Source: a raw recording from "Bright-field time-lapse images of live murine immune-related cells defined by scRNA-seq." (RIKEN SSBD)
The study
The depositors filmed single live mouse cells without labels, then isolated each with an automated cell picker and profiled it by single-cell RNA sequencing, which gave its type. One set covers three cell lines (T cell, leukemia, hematopoietic progenitor), the other primary blood CD4+ T, CD8+ T and B cells.

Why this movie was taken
It is one of many recordings in a collection linking each cell's bright-field appearance over time to its sequencing-defined type; it was not chosen for any event and may be uneventful. This cell was assigned to the T cell line; the three lines were apparently imaged as a mixture (inferred from the file name). Greyscale transmitted light, one focal plane, Nikon Ti2-E, 20x objective. Brightness is optical contrast and depends on focus; there is no reporter. 30 frames, 1 min apart, 0 to 29 min. The field is a 32 x 32 µm crop, apparently re-centred on the cell in each frame, so travel cannot be read from position. The 100 x 100 px frames were enlarged 4x (0.08 µm per pixel as shown), so fine detail is limited; contrast is fixed, with no frames dropped or averaged. No treatment or control is recorded; medium, temperature and substrate are unknown.

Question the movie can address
What do the outline, size, surface and internal texture of this cell look like over 29 min, and do they change?

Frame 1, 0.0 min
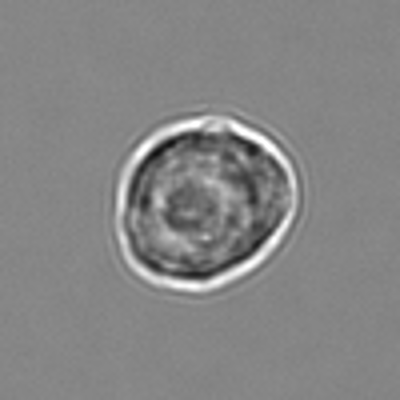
This is a single living mouse cell that sequencing assigned to a T cell line. Like other lymphoid lines, it should carry a large nucleus in a fairly thin shell of cytoplasm holding mitochondria and vesicles. Beneath the membrane, an actomyosin cortex sets surface tension: even tension rounds the cell, while local weakening or actin polymerization lets blebs or protrusions form. With no label or stimulus, the recording asks how shape and internal texture behave at rest over half an hour, as a visible counterpart to the transcriptome.

The cell now looks intact and mostly rounded, about 14 µm across. That is larger than a typical resting blood T cell and fits a growing, cycling line. Its continuous sharp edge and textured interior argue against a lysed cell. The cortex is not uniform, though: the cell bulges into a blunt corner on one side, and a small bump interrupts the rim elsewhere, perhaps a tiny bleb or ruffle. Inside, a rounded body about 4–5 µm wide lies in a paler zone partly bounded by a dark arc, probably a large nucleolus within an off-centre nucleus. Granular cytoplasm is widest between that arc and the blunt corner. This could be a polarized arrangement, but one frame cannot show whether it is moving.

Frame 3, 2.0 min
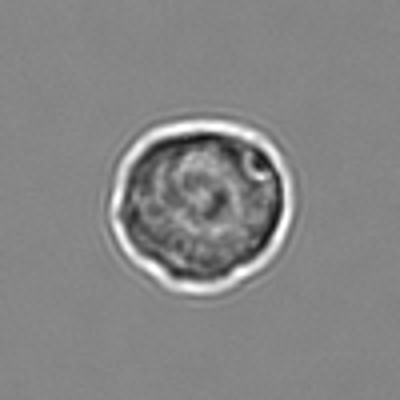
The cell is remodelling its cortex within a minute or two rather than holding a fixed polarity. The blunt corner and the small rim bump are both smoothed away by 1 min, while the opposite border starts to kink. By 2 min that border carries a low bulge about 5 µm wide, flanked by shallow indentations. Overall size stays near 14 µm, so the cell is redistributing its surface rather than swelling. Uneven actomyosin tension probably drives this, letting cytoplasm push out where the cortex yields. Rolling of a loosely attached cell could also bring different contours into view.

A round structure about 2 µm across, with a sharp bright crescent, now lies just inside the rim. It could be a vacuole or macropinosome, or a bleb on the upper or lower surface seen end-on. The single round body I called a nucleolus now appears as two darker patches, which weakens that reading; rotation or a focal shift could explain the change.

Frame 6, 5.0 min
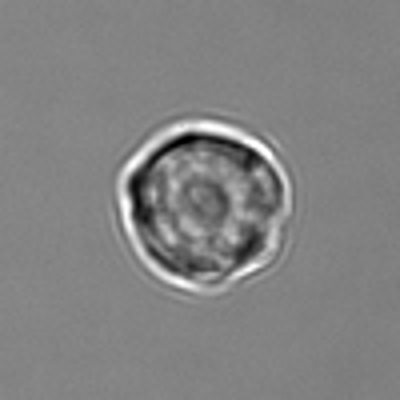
The cell keeps shifting where its cortex yields, and each deformation lasts only a minute or a few. The low bulge persists through 4 min, still flanked by indentations, and a small bump briefly interrupts the opposite rim at 4 min. By 5 min that bump is gone and the bulge has shrunk to a small, weak-edged point, while a blunt corner appears on one side and a shallow, faint-edged lobe, about 5 µm along the rim, on the other. The two weak edges suggest thin blebs or ruffles, probably formed where actomyosin grip on the membrane loosened. Projected area is slightly smaller at 5 min, but the rim halo is dimmer too, so a small focus change could explain that; there is no sign of net swelling, and rolling could still contribute.

The crescent-edged structure is largely lost by 3 min. Such rapid loss fits a retracting surface bleb somewhat better than a lasting vacuole, but it may simply have left focus. A single round body, nearly 4 µm wide, is again clear near the centre, which partly restores the nucleolus reading; the two patches were probably a different view of it.

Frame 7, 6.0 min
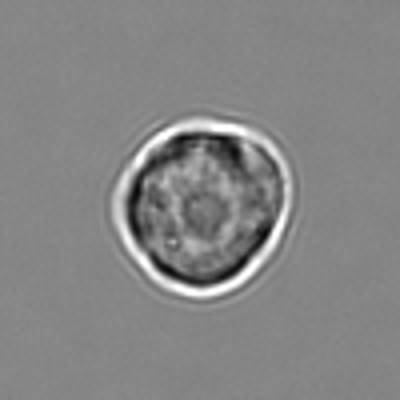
The cell has pulled its faint-edged lobe back in within a minute and restored a continuous, smoother margin, while the blunt corner has relaxed into a broad curve. Such quick recovery is what a living cortex does when actin reassembles under a bleb and myosin draws it in, though a ruffle folding back or slight rolling would look similar. The cortex still is not uniform: on another flank, a gently bulging sector holds pale, texture-poor cytoplasm, set off by a dark band on its inner side. This is probably a broad, low bleb that granules and organelles have not yet filled. Diameter remains about 14 µm, so volume has not obviously changed.

The central round body stays nearly 4 µm wide while the rim changes, which fits a nucleolus better than a surface feature. A bright-centred granule about 1 µm across now stands out in the surrounding material, perhaps a vesicle or lipid droplet that moved into focus.

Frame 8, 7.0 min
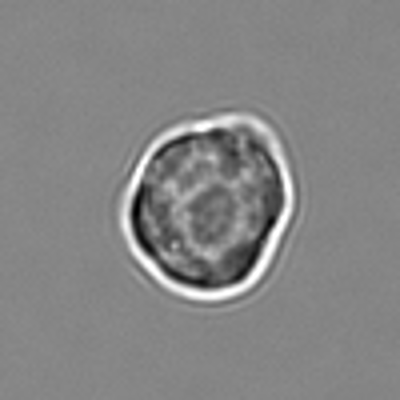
The cell is deforming its cortex locally while its interior stays largely in place, which makes active remodelling a better explanation than rolling for this minute. The bright-centred granule and the central body keep nearly the same relative positions, yet the rim beside the former pale sector now pushes out as a blunt, weak-edged cap about 4 µm wide. A dark arc partly underlies the cap, perhaps the older cortex with membrane lifted off it, as in a bleb; a thin actin-driven ruffle is also possible.

Textured material now occupies much of the pale sector, as expected if cytoplasm flowed into a low bleb, though a focus change could contribute. A neighbouring flank has flattened and slightly indented, leaving the cell modestly elongated, about 15 by 13.5 µm, without obvious swelling. Contraction there may have helped push cytoplasm toward the cap, but the frames cannot show that force.

The central body looks slightly more oval, still compatible with a nucleolus.

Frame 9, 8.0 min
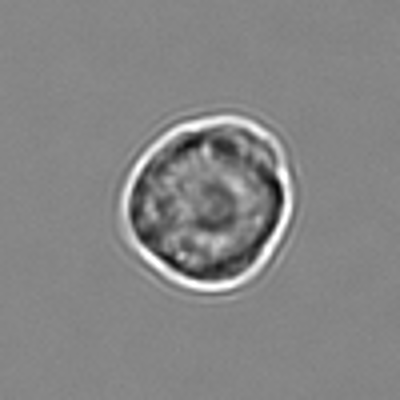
The cell has not simply withdrawn its cap. The blunt, weak-edged protrusion of a minute ago has become a broader, lower bulge, about 8 µm along the rim, with a sharper margin that ends in a small notch. Pale, patchy cytoplasm lies between this margin and a broken dark band that continues the line of the neighbouring cortex. That arrangement fits a bleb spreading sideways while older cortex persists beneath it. The crisper edge might mean that a new cortex is forming, but better focus would look similar. The neighbouring indentation has relaxed and the cell is rounder, near 13.5 µm, so surface has been redistributed without swelling.

The interior is less steady than in the last interval. The central body appears as a smaller, incomplete dark ring, and the bright granule, if it is the same one, sits about 1 µm farther from it. Slight rotation or a focal shift is therefore again plausible alongside cortical remodelling.

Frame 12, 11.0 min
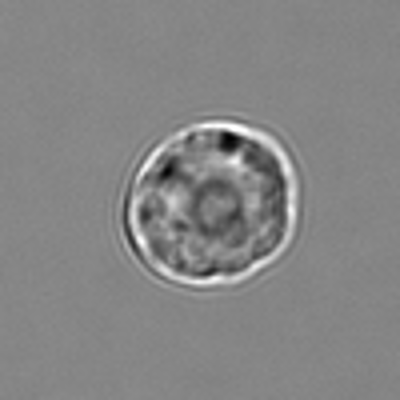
The cell has absorbed one cortical bulge and raised and largely withdrawn another, leaving a smoother outline. At 9 min the earlier bulge is a blunt pole filled with textured cytoplasm, and the dark band at its base is no longer continuous. That would fit old cortex dissolving while organelles move in. By 10 min the pole is smooth, probably with cortex rebuilt beneath the membrane. Meanwhile, nearly opposite, a low bulge with a dark arc at its base and a notch at one end is clear at 9 min. It shrinks to a scalloped edge by 10 min and a shallow indentation by 11 min, as expected for a bleb retracted by actomyosin. The cell is about 13–13.5 µm across and still about a tenth longer than wide, so nothing suggests swelling.

The central body splits into two patches, then returns as a complete ring about 4 µm wide, still compatible with a nucleolus. Beneath the former pole a dark body about 1.5 µm wide sharpens at 10–11 min, with a bright patch on its inner side, perhaps a vesicle or droplet. By 11 min one flank has also lost its bright rim for a dark line outside a brighter one, over about 7 µm. Because the halo dims around the whole cell and projected area is about a tenth lower than at 6–7 min, focus or tilt probably explains much of this change and of the smaller size.

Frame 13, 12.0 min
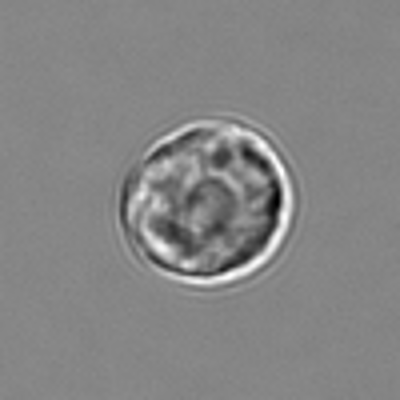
The cell has closed its last indentation, while the weak rim already present on another flank at 11 min has spread. The shallow dent at 11 min is replaced by a smooth, convex margin, as expected if a rebuilt cortex regained even tension there. About a third of a turn away, a dark outer line over a bright, uneven inner one now runs along about 8 µm of margin, against about 7 µm a minute earlier. A low bleb with older cortex beneath lifted membrane, or a thin ruffle, could look like this. However, the outline there moves out by only a few tenths of a micrometre and the rim's shading has become strongly lopsided, so a tilted edge lying out of focus is an equally good reading. The flank beside it has flattened, and diameter stays near 13.5 µm, so there is no obvious swelling.

The central body keeps its position and width of about 4 µm, though its ring is now incomplete, still compatible with a nucleolus. The dark body near the rim now appears as a softer disc farther from the edge, and other dark material there has been rearranged, which a change of tilt or focus could also produce.

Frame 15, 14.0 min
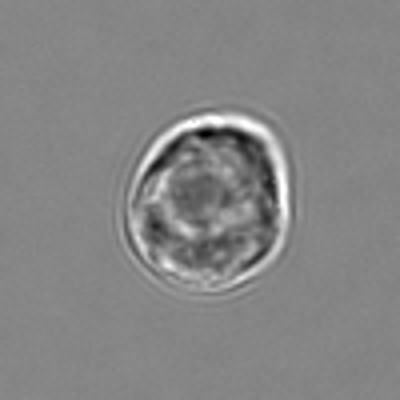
The cell's weak-edged sector is spreading along the rim rather than simply closing. At 13 min the former cap lies within a rounder margin, though its rim is still dark outside and pale within. By 14 min part of that sector remains weak, and the faint edge has extended onto the next flank, where a broad, tapered end holds granular cytoplasm; another side has flattened into a blunt corner. The cell is about 14.5 by 13 µm, so one axis lengthens as the other narrows, without clear swelling.

The balance between weak and strong rim shifts in one rotational sense, by very roughly a quarter turn over two minutes. A cortical weakness travelling around the cell could do this, as circulating blebs do in some other rounded cells. Whole-cell rotation now deserves weight too, because from 12 to 13 min two dark internal patches shift the same way by perhaps 15–30°. A changing tilt would also redistribute the weak rim without any new protrusion.

The central body becomes a broad, blurred disc about 5 µm wide, probably a nucleolus seen at another focus or tilt rather than one that has grown.

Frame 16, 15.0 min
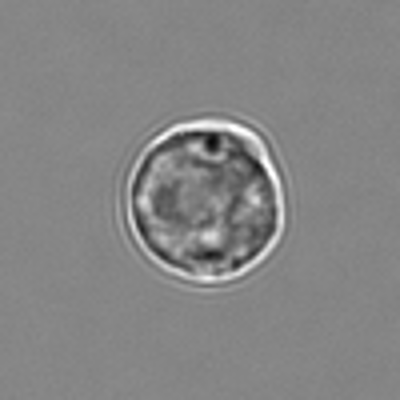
The cell has pulled in its tapered end and rounded up, as expected if the cortex rebuilt itself there and restored more even tension. The weak-edged sector at 14 min now has a continuous, sharp margin, although a dark bar and a pale patch just inside the rim may mark old cortex and a bleb not yet fully absorbed. The outline is now about 13 by 12.5 µm, but its smaller projected area could mean a taller cell or a different focus rather than lost volume.

Nearly opposite, a low bump about 3 µm long holds pale, texture-poor cytoplasm above a dark line, probably a new small bleb. This jump across the cell gives little support to a weakness travelling steadily around the rim.

A sharp dark spot about 1 µm wide, edged by a bright crescent, is again clear under the rim. A similar crescent-edged body lay in almost the same place at 13 min, and a dark body on that flank at 10–11 min, so one vesicle or droplet passing in and out of focus is a fair guess. The central disc is gone, with a smaller dark patch lying off-centre, so tilt, rotation or focus has probably changed too.

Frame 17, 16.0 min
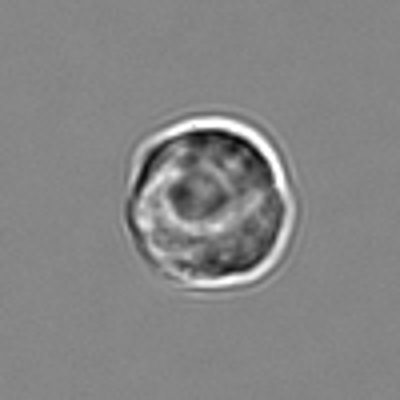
The cell has withdrawn its small bump, and a flank that was weak at 11–14 min is weak again, so the crisp rim at 15 min was only a pause. Where the bump held pale cytoplasm, the margin is smooth again, fitting a small bleb retracted within about a minute. Meanwhile a sector about 8 µm long, on the flank beside the former tapered end's dark bar, has lost its crisp edge and shows a bright inner line beneath a faint outer one. A new low bleb or thin ruffle is possible. Yet this is the same side of the cell that showed a dark outer rim before, and the shading is lopsided again, so an edge tilted out of focus is at least as likely. On the opposite side a small notch leads into a slight bulge already filled with granular cytoplasm. Diameter returns to about 13.5 µm, making real shrinkage at 15 min unlikely.

The central body reappears as a dark-edged disc about 4.5–5 µm wide, while the sharp spot under the rim is gone, leaving only a vague dark patch. The disc therefore probably persisted out of view, still consistent with a nucleolus, as the cell rotated or changed focus.

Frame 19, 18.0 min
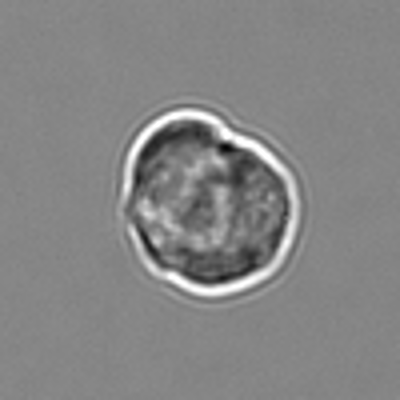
The cell is pushing out one of its broadest lobes so far while the rim that was weak at 16 min becomes crisp again. At 17 min that weak-edged sector is already shorter, and by 18 min it has a mostly continuous, sharp margin broken by a shallow notch. A low bleb retracted or re-lined with actin could do this, but the halo brightens around the whole cell over the same two minutes, so a return toward the earlier focus is also likely. A kink appears in another flank at 17 min and deepens within a minute into a cleft. Beside it, a smooth lobe about 9–10 µm across its base bulges out, ending at a small notch on its other side.

The flank beyond the cleft flattens, so contraction there may have driven cytoplasm into the lobe. The lobe holds grey cytoplasm with no clear cortex band across its base, so it may be a general bulge of weakened cortex rather than membrane lifted from it. The cell lengthens to about 15 by 13.5 µm. A division furrow is unlikely, since the constriction is lopsided.

The central body fades to a faint ring, then an irregular patch, probably through tilt or focus.

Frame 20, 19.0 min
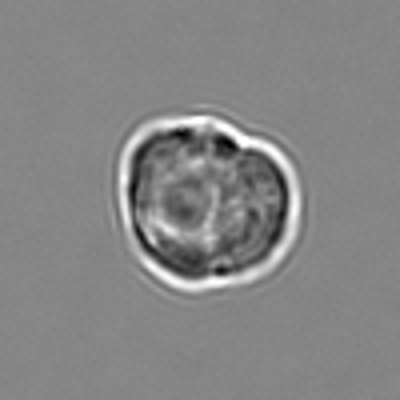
The cell is drawing its broad lobe back in while the flank beyond the cleft, flat a minute ago, rounds outward. Cytoplasm has probably been pushed back as cortical tension recovered over the lobe, whose crown flattens and whose far notch closes into a continuous margin. The cell is again nearly round, about 14 µm across, so this is redistribution without clear swelling. Recovery is incomplete: the cleft persists as a shallower dent, and beside it the lobe's edge forms a small, weak-edged corner between two dark subcortical patches, perhaps a fold of slack membrane or a new small bleb.

A second shallow dent, with a dark spot about 1 µm wide beneath it, now lies roughly opposite the cleft. This weakens my lopsidedness argument against a furrow. However, the central body returns as a rounded disc about 4.5 µm wide, and a persisting nucleolus, if that is what it is, would not fit a dividing cell. Transient cortical folding remains likelier, with focus or tilt contributing to the disc's return.

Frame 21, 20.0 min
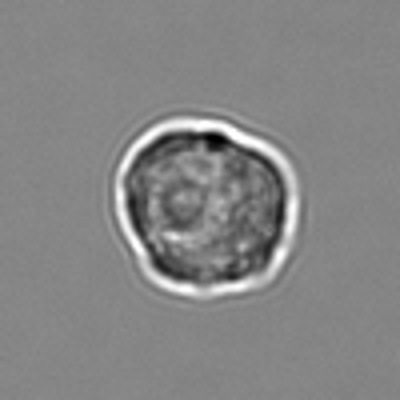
The cell continues to release the folds it made around the broad lobe, and this argues further against a division furrow: the cleft relaxes to a gentle concavity, and the dent opposite has largely flattened as its dark spot fades. The weak-edged corner beside the cleft has a continuous margin again, probably with cortex restored beneath it, although one dark subcortical patch persists as a possible remnant of the fold.

Tension is still uneven. New shallow indentations flank the side opposite the cleft, and the sector between them, about 10 µm wide, forms a low bulge filled with textured cytoplasm. This is probably general yielding of a weaker cortex between tighter patches, rather than membrane lifted free. Diameter stays near 14 µm.

The central body keeps its place but changes from a dark-centred disc to a paler-centred ring about 4 µm wide, and a bright streak remains beside it. Large rotation is therefore unlikely this minute, and a small focus change could explain the body's new look.

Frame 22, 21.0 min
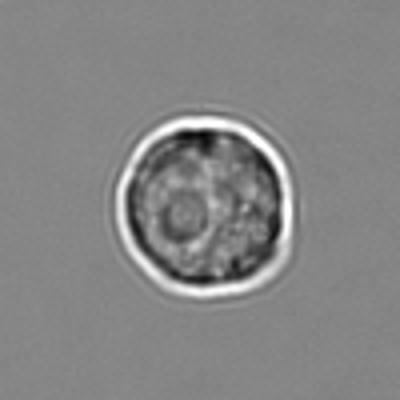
The cell has evened out its surface tension within a minute, rounding to about 14 µm with no sign of swelling. The concavity left by the cleft is now convex, and both indentations opposite it have gone, so the low bulge between them has merged into a smooth curve. Recovery of weak cortex, relaxation of the tighter patches beside it, or both could explain this. A full closing of the cleft makes a division furrow unlikely. The dark patch beneath it persists, so it is probably not just a membrane fold and may be dense material under the cortex.

Rounding is not complete: where one of those indentations lay, about 4 µm of rim is now fainter and slightly angular over dark material, possibly a nascent low bleb or simply tilt.

The central body becomes a clearer disc about 4 µm wide and shifts almost 1 µm away from the former cleft. It lies in a smoother zone beside granular cytoplasm, which supports a nucleolus in an off-centre nucleus, though focus may sharpen this view.

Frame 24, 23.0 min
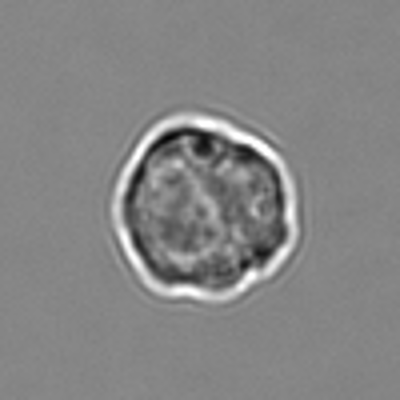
The cell has lost the even tension it reached at 21 min, and its cortex is now puckering at several sites at once. By 22 min the outline is polygonal, with a small dent in one flank and a kink in the neighbouring one. By 23 min the dent has nearly gone, while the kink has become a sharp notch over dark material, and other flanks carry broader, shallow concavities. Beside the notch, a blunt corner about 4 µm long occupies the sector whose rim was faint at 21 min, giving some support to a local weakness there. Contractile actomyosin patches probably pull inward while weaker stretches bulge, though slack membrane could also fold. Diameter remains about 14 µm, so shrinkage is an unlikely cause.

The central disc fades, then gives way to a mottled zone roughly 7–8 µm across, partly bounded by a pale curve. This may be the off-centre nucleus, with chromatin and nucleolar patches seen in another plane. The dark patch near the former cleft sharpens into a pale-ringed spot about 1 µm wide, favouring a vesicle or droplet over a fold.

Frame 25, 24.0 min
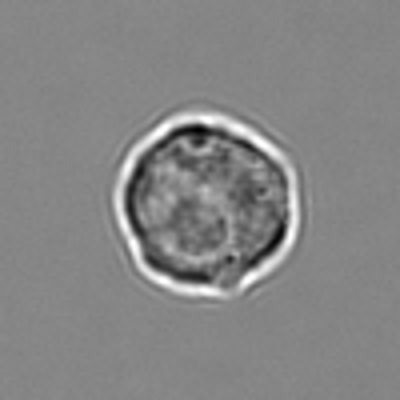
The cell is releasing most of the puckers it made by 23 min, while its cortex opens at one narrow site. The sharp notch and the blunt corner beside it have merged into a smooth margin with a continuous dark inner band, as expected if tension there evened out. The broad concavity on the adjoining side has also filled out. About 2 µm from the old notch, however, the inner band is interrupted over roughly 2 µm, and pale, texture-poor cytoplasm reaches a weak, slightly stepped rim. This is probably a tiny bleb where cortex has thinned or torn, though a membrane fold left by the notch would look similar. A shallow new dent on another flank shows that tension is still uneven. Diameter stays near 14 µm.

The pale curve keeps its place around one side of a darker mottled patch about 4.5 µm wide, making large rotation unlikely. Whether it marks nuclear or nucleolar boundary remains unclear. The pale-ringed spot persists under the rim, still favouring a vesicle or droplet.

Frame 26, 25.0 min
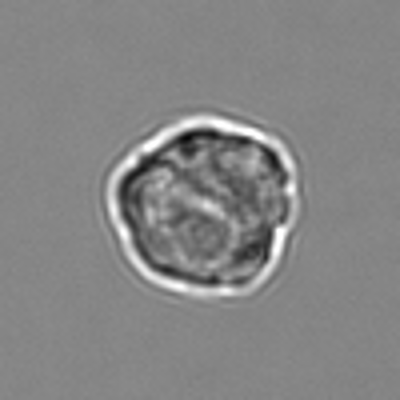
The cell has closed the narrow opening in its cortex within a minute, but its surface is puckering again on other flanks, so tension evens out only locally. Where pale cytoplasm reached a weak rim, the margin is now sharper and almost continuous, forming a blunt corner with a pale strip above its rim and a dark patch farther in. This fits a tiny bleb that spread and was re-lined with cortex, though a membrane fold relaxing would look similar.

On the neighbouring flank, a faint-edged bump about 3.5 µm long now sits between a kink and an abrupt step, probably a new low bleb. Farther around, beside the pale-ringed spot, the margin has flattened and slightly kinked, perhaps through contraction. The cell is only slightly elongated, without clear swelling.

The pale curve now nearly encloses a disc about 4.5 µm wide, so it more likely outlines the presumed nucleolus than the whole nucleus. The pale-ringed spot persists but blurs, so focus may contribute.

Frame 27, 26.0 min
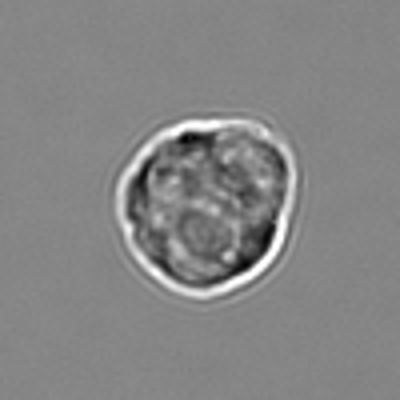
The cell has pulled in the puckers it made by 25 min and let its cortex yield at a new site. The faint-edged bump beside the kink is gone and that flank is smooth, as expected for a small bleb retracted by actomyosin. The neighbouring blunt corner has drawn about 1 µm closer to the central disc. Its pale strip has disappeared and the dark patch now lies against the rim, so cytoplasm was probably squeezed back out of it. The flattened flank has also rounded out, and the cell is about 14 µm across without obvious swelling.

Next to where the pale-ringed spot lay, about 5 µm of margin is now weak-edged over pale cytoplasm, with a dark wedge at one end. This is probably a new low bleb, though a thin ruffle would look similar. The wedge hides or replaces the spot, so I can no longer follow it as a vesicle.

The disc holds its place, about 4.5 µm wide, with a clearer outline and a bright 1 µm granule at its edge. This still fits a nucleolus, with focus probably sharpening it.

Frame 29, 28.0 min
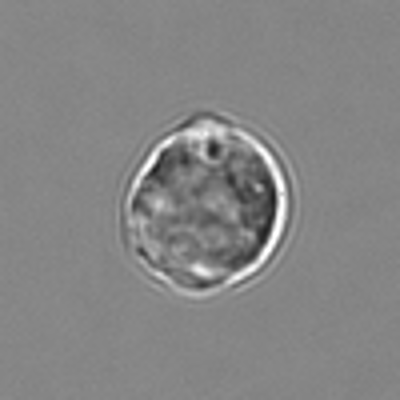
The cell is now yielding at two nearly opposite ends while its flanks draw in, so it becomes roughly a tenth longer than wide, mainly by narrowing, to about 14.5 by 13 µm. The weak sector seen at 26 min does not simply retract: by 27 min its rim is frayed, next to a low bulge with a notch at its far side, and by 28 min a faint-edged, pointed cap about 4–5 µm wide stands over a bright band. The band may be older cortex beneath a bleb, though a ruffle could look similar. Across the cell, a smooth margin at 27 min gives way to a low bulge over a bright streak, possibly a second bleb. Flank contraction could push cytoplasm toward both ends, but no furrow suggests division.

The flank between the two ends has lost its crisp rim over about 6 µm as well, and projected area is about an eighth smaller than at 26 min while the halo dims. Tilt or focus therefore probably contributes to the faint edges and the narrowing, and no change in volume can be read. A dark, pale-ringed spot about 1 µm wide now lies under the pointed cap, on the same flank as the spot last seen at 25 min, so it may be that vesicle or droplet. The nucleolus-like disc dissolves into mottled patches, which the same optical change could explain.

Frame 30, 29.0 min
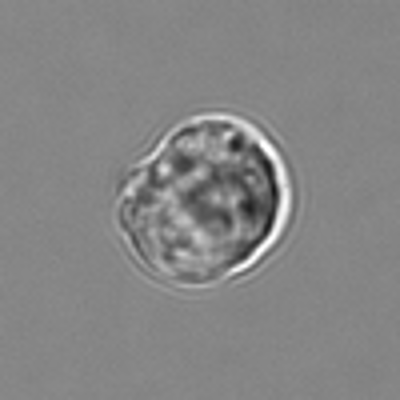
The cell has reshaped both end protrusions within a minute and is now yielding on a flank between them. Where the pointed cap stood, a broad lobe with a smooth, continuous margin holds granular cytoplasm. That fits a bleb that widened, filled and rebuilt its cortex, though a ruffle folding back could look similar. The opposite bulge has merged into an even curve and its bright streak is gone, but the rim there is now too faint to show whether its cortex was repaired. Beside the lobe, the margin dips inward next to a frayed, weak-edged bump about 4–5 µm long, probably a new bleb next to contracting cortex. About 40 percent of the perimeter, all on that side, has a weak rim, so tilt or focus adds to the frayed look.

The dark spot persists under the rim but shifts nearly 2 µm along it, favouring a vesicle or droplet, perhaps carried by cytoplasmic flow or slight rotation. An incomplete dark ring about 4.5 µm wide lies well away from where the disc was at 26 min, so it is only weakly compatible with the same nucleolus.

Across 29 min, the cell stays intact and between about 12.5 and 15 µm wide, without division or lasting polarity. Its shape changes fit repeated local cortical failure and repair, although actin, myosin and focal changes cannot be separated here.

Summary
This T-line cell behaves as a fluid-filled body held by an actomyosin cortex whose tension is probably uneven. Where the cortex weakens or detaches, cytoplasm can push out a bleb or broad bulge; rebuilt actin and myosin can then draw it back. Actin-driven ruffles could look similar.

The cell smoothed its initial corner and bump by 1 min, then raised low bulges and weak-edged lobes through 8 min. It absorbed or withdrew bulges at 9–11 min. From 11 to 17 min mainly one flank had a weak, dark-outlined rim, with a crisper, rounder outline at 15 min; edge tilt or focus probably explains part of this. A broad lobe beside a cleft formed by 18 min, was largely drawn in by 19 min, and the cell rounded at 21 min. Several puckers appeared by 23 min. Protrusions at opposite ends at 28 min were reshaped by 29 min, as a neighbouring flank dipped and yielded. The cell remained intact, without division or lasting polarity.

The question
The movie answers this clearly for outline, but only partly for size, surface and interior. The outline changes nearly every minute: blunt-cornered at 0 min, capped at 7–8 min, clefted at 18 min, round at 21 min, puckered at 23 min, and indented beside a frayed bump at 29 min. Width stays within about 12.5 to 15 µm. Projected area falls about 15 percent by 15 min, rises about 30 percent to 22 min and drops about 20 percent by 29 min, but it follows the brightness of the rim halo, so much of this is probably height or focus; volume was not measured. The surface alternates between smooth and kinked or weak-edged. The interior stays granular, and a rounded body about 4–5 µm wide recurs (0, 16, 26 min) but breaks into patches at 23 and 28 min. Rotation or focus cannot be separated from real internal change.

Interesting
1. The cell makes and removes protrusions within one to a few minutes. I am fairly confident of the shape changes, but only moderately of blebbing. Blebs in Arp3-depleted mouse T cells are about 3 µm wide, expand in about 19 s and retract in about 32 s, while control T cells showed none (PMC7028084); blebs more generally retract over 1–2 min (PMC4632591). One frame per minute could therefore miss whole blebs, and bulges 8–10 µm wide are larger than those T-cell blebs, perhaps general yielding of cortex. The dark-outlined rim at 11–14, 16–17 and 29 min stays on one side of the field, and another T-line cell from this collection shows it on a similar side, so tilt or illumination may contribute. Membrane and F-actin labels with frames every few seconds and z-stacks would test it; Arp2/3 inhibition should suppress ruffles but not blebs.

2. The recurring central body is probably a large nucleolus, as expected in a fast-growing cell (enlarged nucleoli accompany high proliferation, PMC8834138), but its disappearances leave low-to-moderate confidence. A live DNA dye with a fluorescent nucleolar protein, imaged in z-stacks, would identify it and reveal rotation.

3. A dark spot or patch, about 1–1.5 µm wide when sharp, recurs on one flank from 10 min to the end; it is crescent-edged or pale-ringed at 11, 13, 15, 23–25 and 28 min and merges with the dark rim between. It may be one vesicle or lipid droplet going in and out of focus, and its steady position argues against large net in-plane rotation after 10 min. Confidence is low to moderate, since identity cannot be followed through every frame. Lipid-droplet and lysosome dyes with faster tracking would distinguish these.

